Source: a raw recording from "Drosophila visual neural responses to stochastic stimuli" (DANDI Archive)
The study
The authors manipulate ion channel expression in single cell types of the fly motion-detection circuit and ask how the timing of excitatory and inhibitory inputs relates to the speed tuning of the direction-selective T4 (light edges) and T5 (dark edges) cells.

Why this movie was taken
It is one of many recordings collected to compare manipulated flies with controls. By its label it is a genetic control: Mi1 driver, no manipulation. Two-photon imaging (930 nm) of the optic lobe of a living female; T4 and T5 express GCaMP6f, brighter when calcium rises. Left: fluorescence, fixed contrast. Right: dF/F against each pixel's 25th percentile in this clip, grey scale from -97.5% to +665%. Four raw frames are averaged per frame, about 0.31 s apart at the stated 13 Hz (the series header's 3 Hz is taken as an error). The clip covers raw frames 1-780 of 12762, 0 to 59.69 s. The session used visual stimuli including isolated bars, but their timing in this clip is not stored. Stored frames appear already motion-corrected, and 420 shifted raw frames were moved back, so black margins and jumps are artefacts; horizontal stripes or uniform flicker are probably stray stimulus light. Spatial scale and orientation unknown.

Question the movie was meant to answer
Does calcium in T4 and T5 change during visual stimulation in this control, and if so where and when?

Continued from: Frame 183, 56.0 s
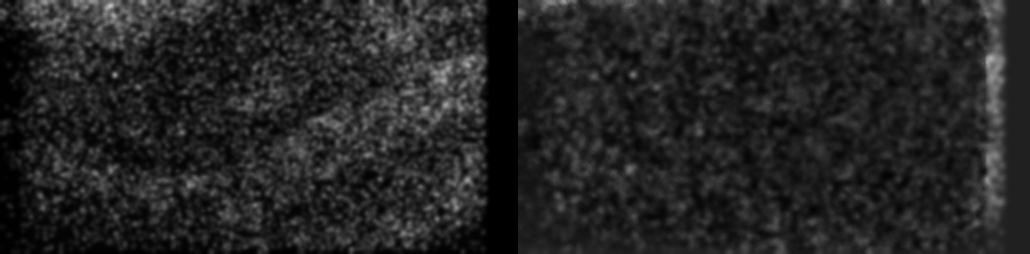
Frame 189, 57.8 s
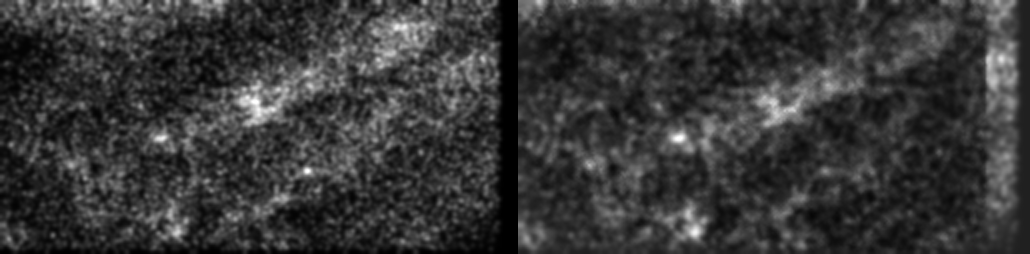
A subset of T4/T5 arbors takes up calcium again, in nearly the layout of the 8 s response. The cells stay near rest to 56.9 s. At 57.2 s weak patches rise near the band's lower end and the opposite border. By 57.5 s a patch in the darker inner tissue leads, with foci on either side. By 57.8 s this inner strip is nearly continuous, reaching farther along the tissue, while a focus at its other end intensifies and a weaker chain appears along the band.

The leading patch, the end focus and the cluster near the opposite border brighten nearly in place, favouring calcium entry, though the tissue still shifts slightly. The strip grows both ways, so these frames show recruitment of columns but no clear direction of travel.

Dark tissue begins to brighten at 57.2-57.5 s, as it did near 8 and 33 s, so a brightening screen probably accompanies this onset too. The starting place resembles 8 s, about 49 s earlier, more than 33 s, when the upper end led. A repeat of the 8 s stimulus is therefore plausible, though the stimulus record is missing.

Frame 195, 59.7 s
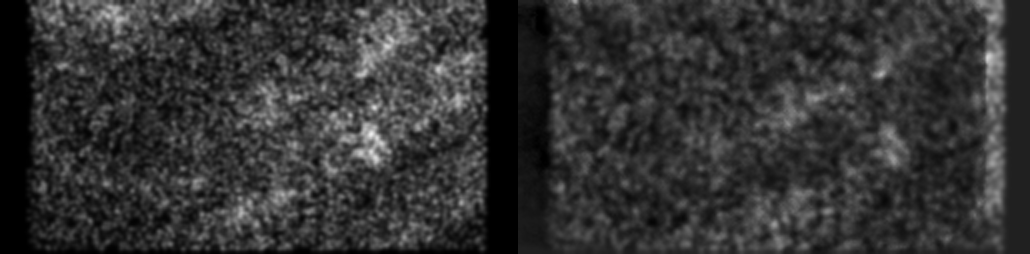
A subset of T4/T5 arbors completes a travelling calcium response that then declines, and the direction left open at 57.8 s is now readable. In the inner strip, the focus at the lower end fades by 58.5 s while the middle patch peaks at 58.2-58.5 s and the far half, toward the opposite end, brightens. The oblique band follows later in the same direction: foci at its lower end strengthen at 58.5-58.8 s, then a patch farther along at 59.1-59.4 s. Successive recruitment of columns in two parallel strips again suits an edge or bar crossing a shared retinotopic map, though the stimulus is unconfirmed.

The inner strip fades over about 0.9 s while staying nearly in place, which fits GCaMP6f decay after calcium entry stops. A tissue jump at 59.7 s may exaggerate the final loss, and the band patch remains modestly raised.

These control T4/T5 arbors therefore probably respond in brief, local, repeatable episodes, but neither cell type nor evoking stimulus can be assigned from this clip.

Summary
T4 and T5 compare excitatory and inhibitory inputs with different timing, so in other work they respond mainly to edges moving in their preferred direction. In this clip their arbors stayed near resting calcium most of the time, with brief local rises that swept along the tissue. At 8-10.5 s an inner strip activated from its lower to its upper end, joined from 9.2 s by a strip along the outer side of the oblique band; a similar response ran at 57.2-59.4 s. The band was crossed in the same direction at 13.2-15.7 and 24.6-26.8 s, and in the opposite direction at 33-35.4 s, with the inner strip, and at 45-47.7 s. Both reversed sweeps ended in bright foci near the far border. A separate, even glow covered dark and bright tissue alike from 8 to 27 s, 33 to 51 s and after 57 s. It is probably stray light from a bright stimulus screen, not calcium, and between sweeps the arbors were quiet beneath it. Tissue shifts blur amplitudes, but were much smaller than the distances travelled.

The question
Yes, very probably. Calcium changes in this control's T4/T5 population in brief, ordered sweeps, at about 8-10.5, 12.6-15.7, 24.6-27, 33-35.4, 45-47.7 and 57.2-59.4 s. Each engages strips of arbors in and beside the oblique band, and the order of recruitment reverses between episodes, which focus change explains poorly. Two observations tie the sweeps to the stimulus. The even glow, probably screen light, rises just as the 8, 33 and 57 s responses begin and falls around the end of those near 25 and 46 s. Other control flies also show local rises near 12, 24-26, 34 and 46 s, and at least two of them reverse direction between the earlier and later pairs. The stimulus record itself is missing, so latency, speed tuning and the edge or bar shown cannot be read. The strips cannot be assigned to a neuropil, a layer, or T4 versus T5.

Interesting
1. Sweeps near 14 and 25 s ran up the band, those near 34 and 46 s ran down it. T4/T5 may be following edges or bars moving in opposite directions across one retinotopic map. Fairly sure of the reversal, which recurs in other controls; its cause is inferred. Align the full recording to the stimulus log and test whether sweep direction predicts motion direction.

2. The inner strip dominated when the glow rose, near 8, 33 and 57 s, while the sweeps near 25 and 46 s, around which the glow fell, centred on the band. The layouts could reflect T4 and light edges versus T5 and dark edges, or different direction layers or neuropils. Low confidence. Use T4-only and T5-only drivers with anatomical markers and single light or dark edges.

3. A far-border spot became a chain at 35.1-35.4 and 47.4-47.7 s, at the end of both downward sweeps. It is probably the last set of columns recruited, though a shift of one bright process is possible. Moderate confidence. Co-express a calcium-insensitive red marker and image volumetrically: movement should change both signals, calcium entry only GCaMP6f.

